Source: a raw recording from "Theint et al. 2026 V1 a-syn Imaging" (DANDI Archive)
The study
Thy1-jRGECO1a mice were injected in primary visual cortex (V1) with alpha-synuclein pre-formed fibrils, which seed aggregates in neurons, or with a control solution. They were imaged awake through a cranial window over the following months, to ask how this pathology affects spontaneous and visually evoked activity.

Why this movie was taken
It is one of many such recordings and was not chosen for what it shows. Mouse 408, awake and head-fixed, 5 months after injection (fibrils or control not stated), upper V1, 63 µm deep. Left: two-photon fluorescence of jRGECO1a, a red calcium indicator that brightens when neurons and their processes fire; it does not report aggregates. Right: same field, dF/F against each pixel's 30th percentile in this clip, 0% black to +60% white; faint flickering grain is photon noise. By protocol, gratings in one of 8 directions were shown to the opposite eye for 1 s, with 3 s gray between; onsets and directions are not in the file. 150 frames, 0.4 s apart (four 10 Hz frames averaged, blurring fast events), 0 to 59.6 s, an excerpt. Pixels 1.1 µm. Aligned sideways and smoothed; motion in depth and bleaching uncorrected.

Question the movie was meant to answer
What activity, if any, appears in this field during grating presentation, where and when?

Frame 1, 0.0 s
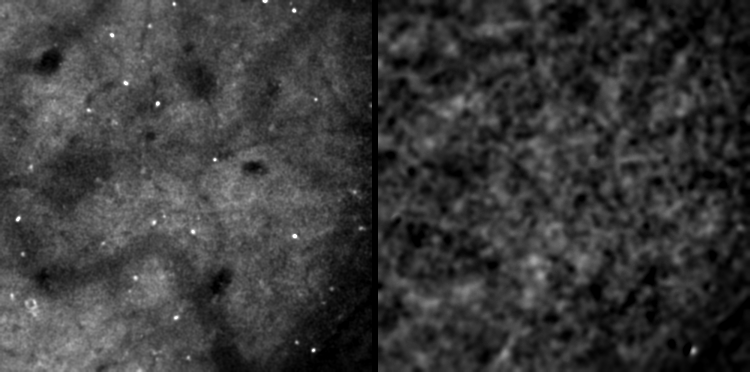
This field lies in layer 1 or at the layer 1/2 border of visual cortex, where neuropil dominates: the apical tufts of deeper pyramidal neurons meet axons from local, thalamic and higher cortical sources. Thy1 drives jRGECO1a mainly in excitatory pyramidal neurons, so the diffuse glow is mostly their intermingled fine dendrites and axons, with no clear array of cell bodies. Blood vessels carry no indicator and shade what lies beneath, which probably explains the dark branching bands and oval gaps. The compact bright dots could be indicator trapped in lysosomes, where jRGECO1a accumulates and stops responding in mouse V1 [PMC4846379], or autofluorescent lipofuscin; they cannot be read as synuclein aggregates.

When neurons fire or dendrites spike, calcium enters through voltage-gated channels and the indicator brightens. Gratings should drive orientation-tuned subsets, and the experiment asks whether fibril-seeded pathology alters that drive or spontaneous firing; this animal's treatment is unknown.

The neuropil is already raised at the start: dF/F is spread over nearly the whole field, about 12% above its quiet level on average, so a bout of shared activity is probably under way. A small spot near the dim edge of the field and a few faint short streaks might be active processes, but one frame cannot separate them from noise, and whether a grating is on is unknown.

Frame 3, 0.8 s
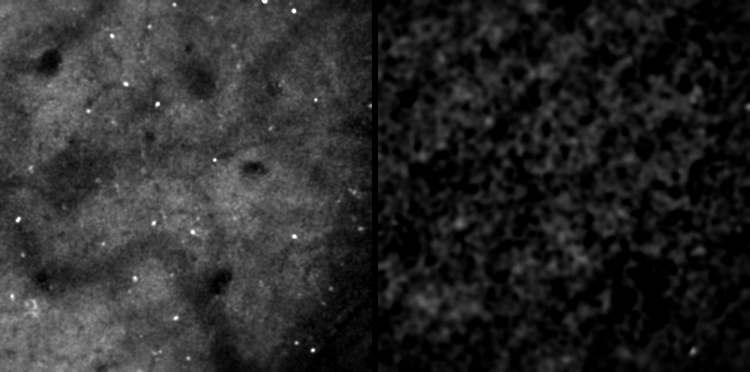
The neuropil quiets over this interval. The widespread dF/F holds at 0.4 s, then drops across nearly the whole field by 0.8 s, leaving only faint patches. A fall shared by so many intermingled dendrites and axons fits the end of a small, synchronous bout of input, with calcium being pumped out and jRGECO1a releasing it over several hundred milliseconds; its signal halves in about 0.4 s after a visual stimulus in mouse V1 [PMC4846379]. A grating response ending, or a drop in spontaneous or arousal-linked drive, would look alike without stimulus times. A slight shift in depth may contribute, since some faint puncta change between these frames.

One compact spot brightens at 0.4 s and has nearly gone by 0.8 s, possibly a short stretch of dendrite or a bouton firing briefly, though a single frame is weak evidence. The earlier faint streaks do not persist, while the spot near the dim edge remains weakly visible.

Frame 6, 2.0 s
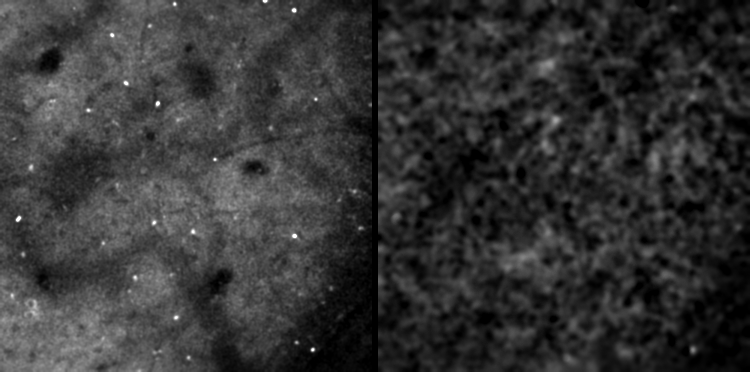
The neuropil reaches its quietest point so far at 1.2 s, then brightens across most of the field in one 0.4 s step by 1.6 s and slightly further by 2.0 s, when it averages about 9% above its quiet level. Many intermingled dendrites and axons are probably receiving a new shared input, slightly stronger in patches. The rise starts less than a second after the earlier signal faded, too soon for both to be simple onset responses to successive gratings 4 s apart; at least one is probably spontaneous, arousal-linked or an offset response.

Movement in depth explains this rise poorly. A thin dark line, probably a capillary, stands out more beside the central vessel gap, but a capillary without indicator looks darker whenever the tissue around it brightens, and the fine structure of the field otherwise hardly changes over these frames.

At 1.6 s a thin curved streak brightens over about 25 µm and is lost by 2.0 s. Its shape suits a dendrite or axon segment briefly loaded with calcium, but one frame cannot establish that.

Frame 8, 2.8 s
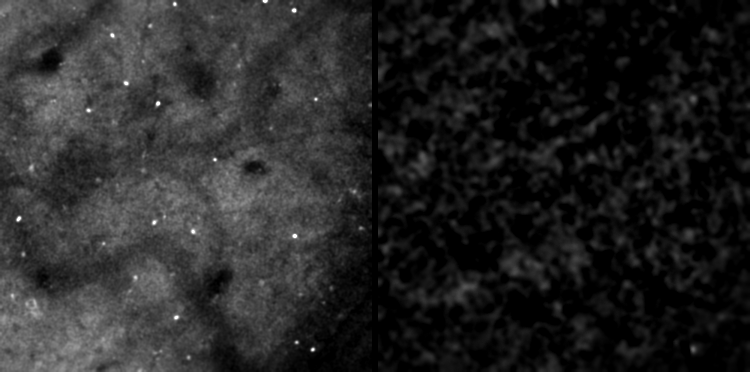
The neuropil's weak shared signal collapses again, falling across most of the field by 2.4 s and to scattered faint patches by 2.8 s. The first step is the better evidence for calcium: the capillary beside the central vessel gap stays sharp at 2.4 s, so the plane had probably moved little while the dendrites and axons dimmed. Extrusion of calcium after brief, synchronous input would fit, as would withdrawal of an arousal-linked drive.

The second step is less secure. By 2.8 s that capillary and a small dark gap nearby have faded and other vessel outlines have changed, so the tissue has probably shifted a little in depth, as when an awake mouse moves.

The brighter patches of neuropil at 2.0 s fade with their surroundings, and no individual dendrite or bouton clearly fires. The spot near the dim edge remains weakly visible.

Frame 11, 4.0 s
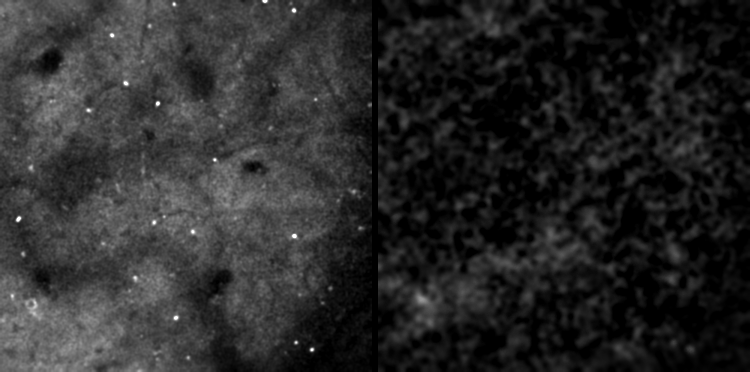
The neuropil stays mostly quiet while a weak, local brightening builds near the broad vessel shadow in the lower field. Patches along this band are faint at 2.8 s and spread by 3.6 s. By 4.0 s a compact focus stands out at one end, beside a small ring-shaped structure, while weak signal also returns elsewhere. Persistence over several frames makes the band more than noise; local input to dendrites and axons could produce it.

A vascular or movement origin is at least as plausible. The band follows a vessel, where low baseline fluorescence inflates dF/F, and another vessel-side band appears briefly at 3.6 s. The small dark gap returns and fine dark lines sharpen, so depth is probably changing again. The focus is a candidate bouton or dendritic event, but only one frame old.

The spot near the dim edge seems to lie over a persistent bright punctum, so movement, rather than the firing process I suggested, probably explains it.

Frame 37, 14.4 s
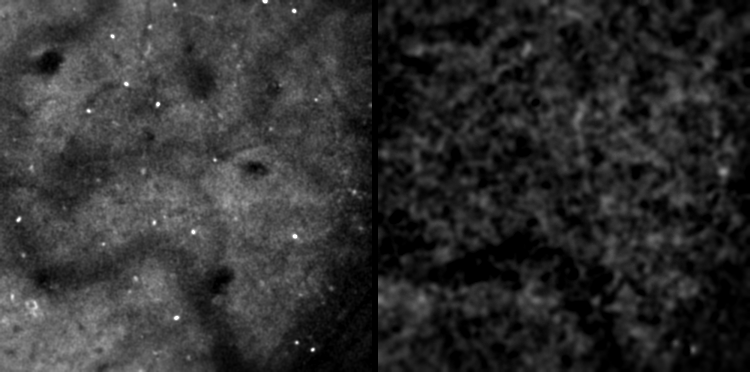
The neuropil falls into a rhythm over this interval. Shared rises peak at 5.6 to 6.0 s and 9.6 s, and another builds from 12.8 s and stays up through 14.4 s, with quiet spells between (lowest near 8.0 and 11.2 s). With the rise at 1.6 to 2.0 s, the neuropil is up about 1.6 s into each of four successive 4 s periods. That is the grating interval, so weak visual drive to many dendrites and axons is now plausible, although onsets are unknown and the last rise starts early.

The clearest single-process activity so far comes at 14.0 s, when a thin, bent process beside the central vessel gap brightens by about 25% over roughly 100 µm, then has largely faded by 14.4 s. Calcium probably enters a dendrite during a local or back-propagating spike, or an axon; a brief depth shift remains possible. A shorter process nearer the upper edge brightens at 13.2 s, and another is starting at 14.4 s.

At 9.2 s the ring-shaped structure near the lower vessel brightens abruptly, then fades over about a second. Such a time course suits a calcium transient in a small cell body, whose nucleus jRGECO1a does not enter.

The broad lower vessel's shadow is darker from 13.6 s, consistent with dilation or movement.

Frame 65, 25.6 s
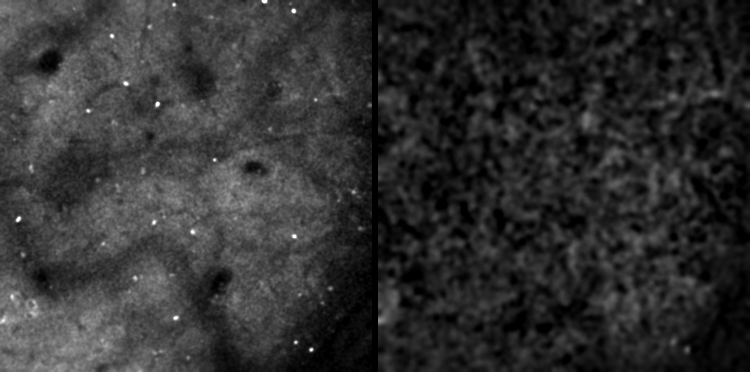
The neuropil repeats its shared rise every 4 s: strongly at 17.6 to 18.0 s, more gradually around 21.2 to 21.6 s, and again at 25.6 s, with lows at 16.0, 19.2 and 22.8 s. These follow the rises at about 1.6, 5.6, 9.6 and 13.6 s, so seven successive grating periods each contain a rise at nearly the same phase. Spontaneous activity would rarely keep such time, and visual drive to many dendrites and axons is now the likeliest reading, with arousal or movement locked to the stimulus still possible. Smaller flickers at 23.2 and 24.0 to 24.4 s fall off this phase. At 17.6 to 18.0 s the tissue along the broad lower vessel is brightest.

Individual processes fire as well. A curved process near the upper edge brightens from 14.4 s, peaks at 14.8 s about 27% above rest and fades by 15.2 s, a rise and decay suited to calcium. At 22.0 s a beaded oblique process lights up beside the lower vessel gap, and at 24.0 s a short oblique one brightens above the lower vessel for a single frame.

The lower vessel's shadow recovers in one step by 14.8 s, faster than a vessel would be expected to narrow, so movement probably caused its darkening.

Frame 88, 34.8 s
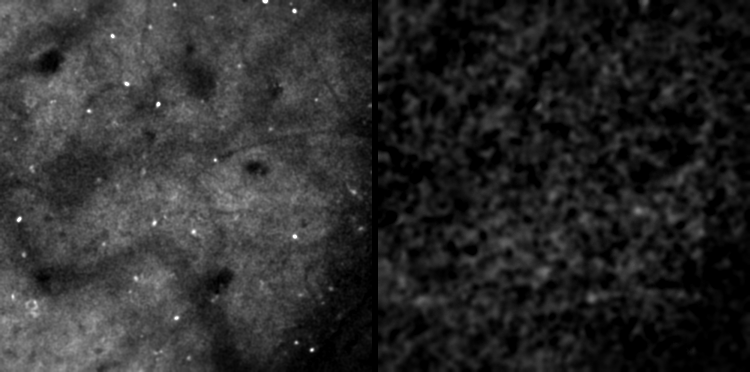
The neuropil holds its rise from 25.6 to 26.8 s, quiets by 29.2 s, rises again at 29.6 to 30.0 s, then goes through a long quiet stretch. The 29.6 s rise is again 4 s after the last and keeps the phase of the earlier ones, which strengthens the case for grating drive to many dendrites and axons. The next expected slot, 33.6 s, brings only a slight lift, so the response may vary with grating direction or with the mouse's state. The clearer rise at 34.8 s lasts one frame and falls about 1.2 s late, so it is probably spontaneous, arousal-linked or movement.

At 26.0 s another small ring-shaped cell, beside the pair near the lower vessel, and a neighbour at the field edge brighten, then fade within about a second while the pair changes little. Separate transients in adjacent bodies fit calcium in small neurons better than a common change of focus.

A thin oblique streak beside the central vessel gap at 34.0 s might be one active process. At 34.8 s two compact foci appear, one beside the lower vessel gap, too briefly to call boutons or dendritic spikes.

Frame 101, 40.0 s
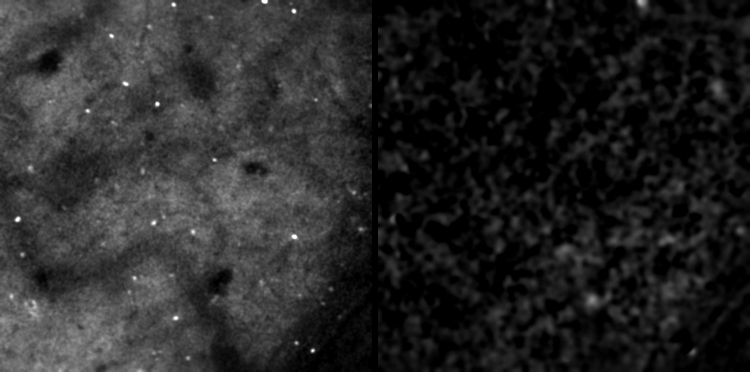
The neuropil produces its strongest shared rise in the frames examined so far. After a low from 35.2 to 36.4 s, dF/F climbs to a field-wide peak at 37.6 to 38.0 s, about 13% above the quiet level, then falls by half at 38.4 s and fades to patchy, low levels by 39.2 and 40.0 s. The lower vessel gap stays flat at the peak and the central gap brightens less than its surroundings, favouring calcium in indicator-filled dendrites and axons over uniform brightening. The rise comes 12 s after the 25.6 s one, on the phase of the 4 s rhythm, so grating drive is likely.

At 38.0 s a branched process beside the lower vessel gap flares by about 50% along nearly 100 µm, the brightest local event so far. Half the signal remains at 38.4 s and nearly none at 38.8 s, as expected for a calcium transient in a dendrite or axon. Its shape matches the process that lit up at 22.0 s, so one neuron has probably been recruited twice, 16 s apart. The weaker 40.0 s focus lies tens of micrometres away and could be a punctum moving in depth.

The broad lower vessel's shadow darkens in one step at 38.4 s and stays dark to 39.6 s; movement is likelier than dilation at that speed.

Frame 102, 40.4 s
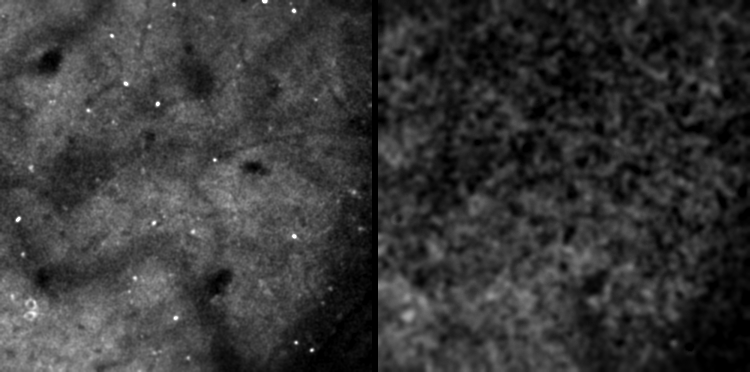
The neuropil leaves its quiet state within one 0.4 s step. dF/F spreads over most of the field, strongest around and below the broad lower vessel and weaker in the upper field. Calcium entering many dendrites and axons through shared input could produce this, and the uneven strength might reflect local differences in drive.

Depth movement is at least as likely a contributor this time. The lower vessel's shadow recovers in the same step, fine structure across the field returns toward its usual appearance, and the 40.0 s focus beside the lower vessel gap vanishes along with signal over two persistent puncta. The ring-shaped structure near the lower vessel resolves into two clear rings, the lower of which brightens most. Refocusing may sharpen them, but a calcium transient in one of these small cell bodies, like the earlier ones, remains possible.

This rise comes about 2.4 s after the 38.0 s peak, more than a second ahead of the 4 s rhythm. If neural, its onset is more easily arousal-linked or spontaneous than a grating onset response.

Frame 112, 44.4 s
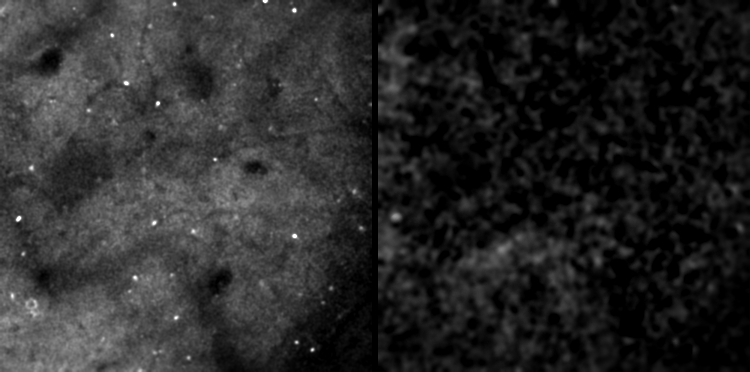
The neuropil sustains the shared rise for about a second, then returns to rest. dF/F stays up at 41.2 and 41.6 s but shifts away from the tissue around the lower vessel toward the middle and upper field. It drops by 42.4 s and is nearly absent at 43.2 s. By 41.6 s only one of the two rings is clear, so the refocusing at 40.4 s had at least partly reversed while the signal persisted, which favours calcium in many dendrites and axons for this later part. The rise spans 41.6 s, 4 s after the 37.6 s peak, so my "ahead of phase" objection was too strong; grating drive and arousal both remain possible.

A short oblique streak at 41.6 s, just above the lower vessel, might be one active process, but it lasts a single frame.

By 44.4 s weak signal returns, strongest along that vessel's margin, where it had been low at 41.6 s; vessel or depth change may explain it. The compact spot at 43.2 to 44.4 s lies over a persistent punctum, so movement is likelier than firing.

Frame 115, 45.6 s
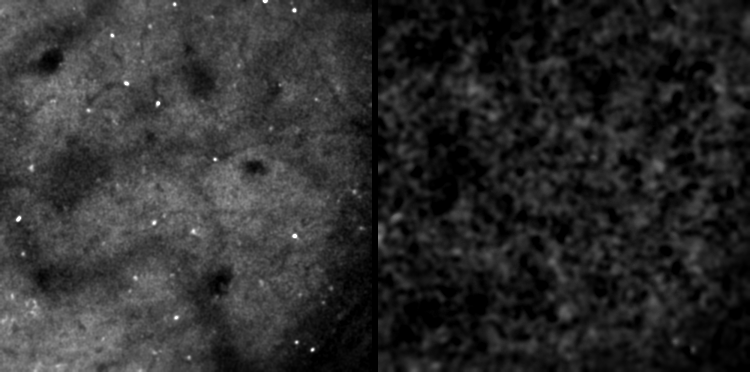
The neuropil passes from a local brightening to a weak shared rise. From 44.4 to 44.8 s, dF/F extends along the broad lower vessel toward the ring-shaped structures while the upper field stays mostly quiet. That band breaks up by 45.2 s, but the field as a whole keeps climbing, and by 45.6 s the signal covers the middle and upper field, with the tissue around that vessel now low. The vessel-following shape and quick reversal of the band favour vessel or depth change over a local cluster of active dendrites.

The broad rise comes 4 s after the one at 41.6 s and 8 s after the 37.6 s rise, so it supports weak grating drive to many dendrites and axons. It is weaker than those two and builds gradually, without the sharp onset seen at 37.6 s. The rings look less distinct by 45.6 s, so some depth change may contribute, but fine structure elsewhere in the field stays much the same.

No single process clearly fires. The compact spot persists over its punctum, still more like movement than firing.

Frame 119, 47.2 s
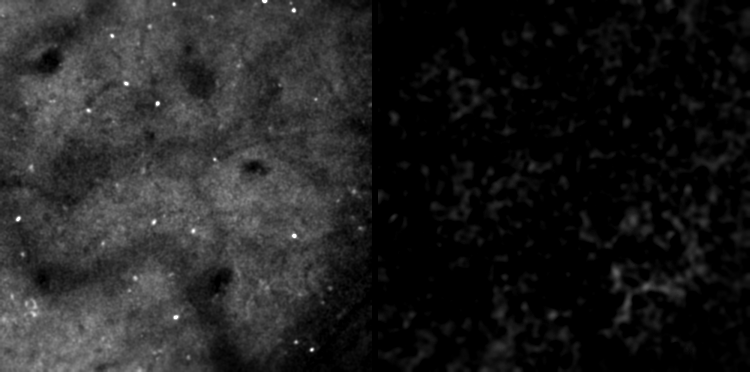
The neuropil's weak shared rise ends, while two local processes stand out. dF/F is still widespread at 46.0 s, falls sharply by 46.4 s and is nearly absent over most of the field by 47.2 s, as expected when brief, shared calcium entry into dendrites and axons is cleared.

At 46.0 s a short bent process beside the central vessel gap brightens by about 20% in both raw fluorescence and dF/F, then is gone by 46.4 s. Its course matches the process seen at 14.0 s better than anything else so far, so the same dendrite or axon has probably been recruited again. Both events come late in a shared rise, at the same phase of the 4 s rhythm. The 32 s interval is eight grating periods, but the direction order is unknown.

At 47.2 s a branched pattern appears beside the lower vessel gap against quiet surroundings, with faint raw streaks. It lies close to the process that flared at 38.0 s but follows a different course, so it is probably another dendrite or axon with a brief calcium rise. It falls between shared rises, so it may be spontaneous; refocusing of that process remains possible.

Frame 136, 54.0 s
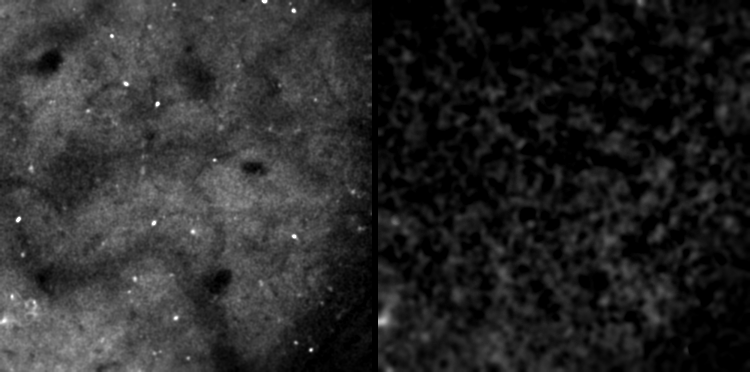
The neuropil is again in a weak shared rise, after two others. dF/F jumps at 49.6 s and peaks at 50.0 s, about 8% above the quiet level, partly falls at 50.4 s, recovers by 51.2 to 51.6 s, then declines to near silence at 52.8 s before returning at 53.6 and 54.0 s, stronger in the lower half. The 49.6 and 53.6 s rises come 12 and 16 s after the one at 37.6 s, on the phase the neuropil has kept since early in the clip, which further supports grating drive to many dendrites and axons. The 51.2 to 51.6 s rebound falls off that phase; it could be an offset response, arousal or movement.

At 50.0 s a long, oblique process beside the central vessel gap brightens by about 25% in raw fluorescence and dF/F, then is gone by 50.4 s. Brief calcium entry into a dendrite or axon is probable. It takes a different course from the bent process active at 14.0 and 46.0 s, so a second process is probably firing in the same neighbourhood.

By 54.0 s a bright focus at the field edge near the rings is up by more than a quarter, without matching change in the puncta elsewhere. It also brightened at 26.0 s; calcium in a small cell body is more likely than movement.

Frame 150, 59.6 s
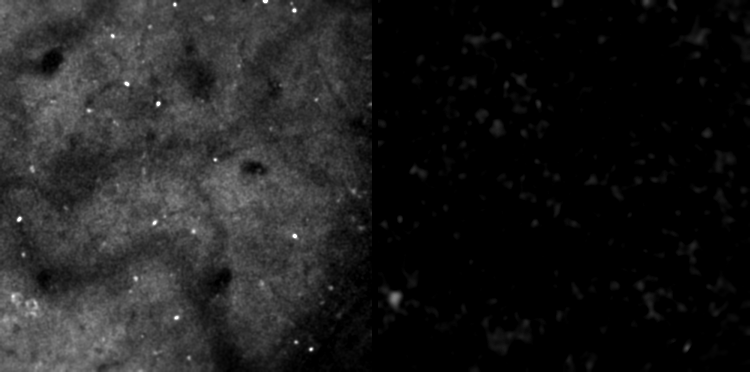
The neuropil falls to its lowest level at 54.8 to 55.2 s, then goes through one more shared rise and ends near silence. dF/F builds from 56.8 s, peaks across the field at 57.6 s, and is nearly gone by 59.6 s. The peak comes 4 s after the 53.6 s rise and 20 s after the 37.6 s rise, completing a run in which almost every 4 s period has carried a rise at this phase, as expected if gratings drive many dendrites and axons.

Near the lower vessel, a small ring-shaped cell and its neighbour at the field edge brighten by about a quarter at 57.6 s and fade over the next second, much as they did at 26.0 s, while the other rings change less. Calcium in small cell bodies fits better than refocusing of the whole group. The same ring is bright again at 59.6 s while the neuropil is quiet, so it can act independently of its surroundings.

At 58.0 s, two thin oblique processes near the upper edge brighten by about 20 to 30% in raw fluorescence and dF/F, then fade by 58.4 s, probably from brief calcium entry. A fainter streak beside the central vessel gap resembles the process seen at 50.0 s rather than the one at 14.0 and 46.0 s. Without onset times, visual drive is inferred rather than shown.

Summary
Excitatory neurons send dendrites and axons into this superficial neuropil. Calcium entering during spikes or dendritic events brightens jRGECO1a, then extrusion returns it to rest. Here many intermingled processes share field-wide rises of roughly 5 to 13%, lasting about a second, separated by quiet spells. They recur on a 4 s rhythm, near 1.6, 5.6, 9.6, 13.6, 17.6, 21.6, 25.6, 29.6, 37.6, 41.6, 45.6, 49.6, 53.6 and 57.6 s; only 33.6 s is nearly empty. The strongest peaks at 38.0 s. Others fall off the rhythm (0.0, 34.8, 40.4, 51.2 to 51.6 s).

Thin processes fire individually: beside the central vessel gap at 14.0, 46.0, 50.0 and faintly 58.0 s, beside the lower vessel gap at 22.0, 38.0 and 47.2 s, above the lower vessel at 24.0 s, and nearer the upper edge at 13.2, 14.8 and 58.0 s. Most are gone within 0.4 to 0.8 s. A few ring-shaped bodies near the lower vessel also brighten briefly.

The awake brain also moves a little in depth, clearest around 38.4 to 40.4 s, so some compact spots over persistent puncta are probably refocusing.

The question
The movie answers it in good part. Shared neuropil activity occurs across the field, roughly twice as strong around the central and lower vessel gaps as elsewhere, with brief events in single processes and small cells.

Gratings probably drive much of it. Four seconds, the grating period, is the strongest period in the field's signal, carries nearly a third of its variance and keeps the same phase in both halves of the clip. Shuffling the phase of each period abolishes it (p < 0.001), and a black-screen recording from another mouse lacks it. The strongest single-process events also cluster late in the rises (five of the nine clearest at the same 0.4 s of the cycle). Stray monitor light is unlikely, because the darkest corner barely changes, and the persistent puncta vary too little for focus to explain the rhythm. In layer 2/3 of mouse V1, neuropil responds to gratings reliably and coherently over at least 200 µm [PMC5519560]. Arousal or small movements locked to the stimulus remain possible. Without onsets and directions, latency and tuning cannot be judged, and without treatment or a matched control, neither can any fibril effect.

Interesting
1. Some processes are recruited repeatedly. A bent one beside the central vessel gap brightens at 14.0 and 46.0 s, a different oblique one there at 50.0 and faintly 58.0 s, and a branched one beside the lower vessel gap at 22.0 and 38.0 s, the last by about 50%. All six fall at the same phase of the 4 s rhythm, so they may be dendrites or axons tuned to particular gratings. Confidence is high that calcium enters at 38.0 s, moderate elsewhere and for recurrence, low for tuning. Tracing them in a depth stack and aligning 10 Hz data to stimulus directions would test this.

2. The broad lower vessel's shadow darkens by about 5% at 13.6 to 14.4 s and 38.4 to 39.6 s, after neuropil rises. The changes start or end within one 0.4 s frame, which favours movement over dilation coupled to activity. Confidence is moderate. Labelled plasma, with diameter measured beside depth-corrected calcium, would separate them.

3. Ring-shaped structures about 12 µm across near that vessel brighten separately (9.2, 26.0, 57.6 s, perhaps 40.4 s) by about a quarter and fade over about a second. They are probably small neurons, since jRGECO1a carries a nuclear export signal that keeps nuclei dark [PMC6181368]; in another recording from this mouse, a similar ring flares together with its processes. Confidence is moderate for calcium and for identity; autofluorescent perivascular cells or refocusing remain possible, especially at 40.4 s. Spectral imaging, a depth stack and post-mortem staining would help.

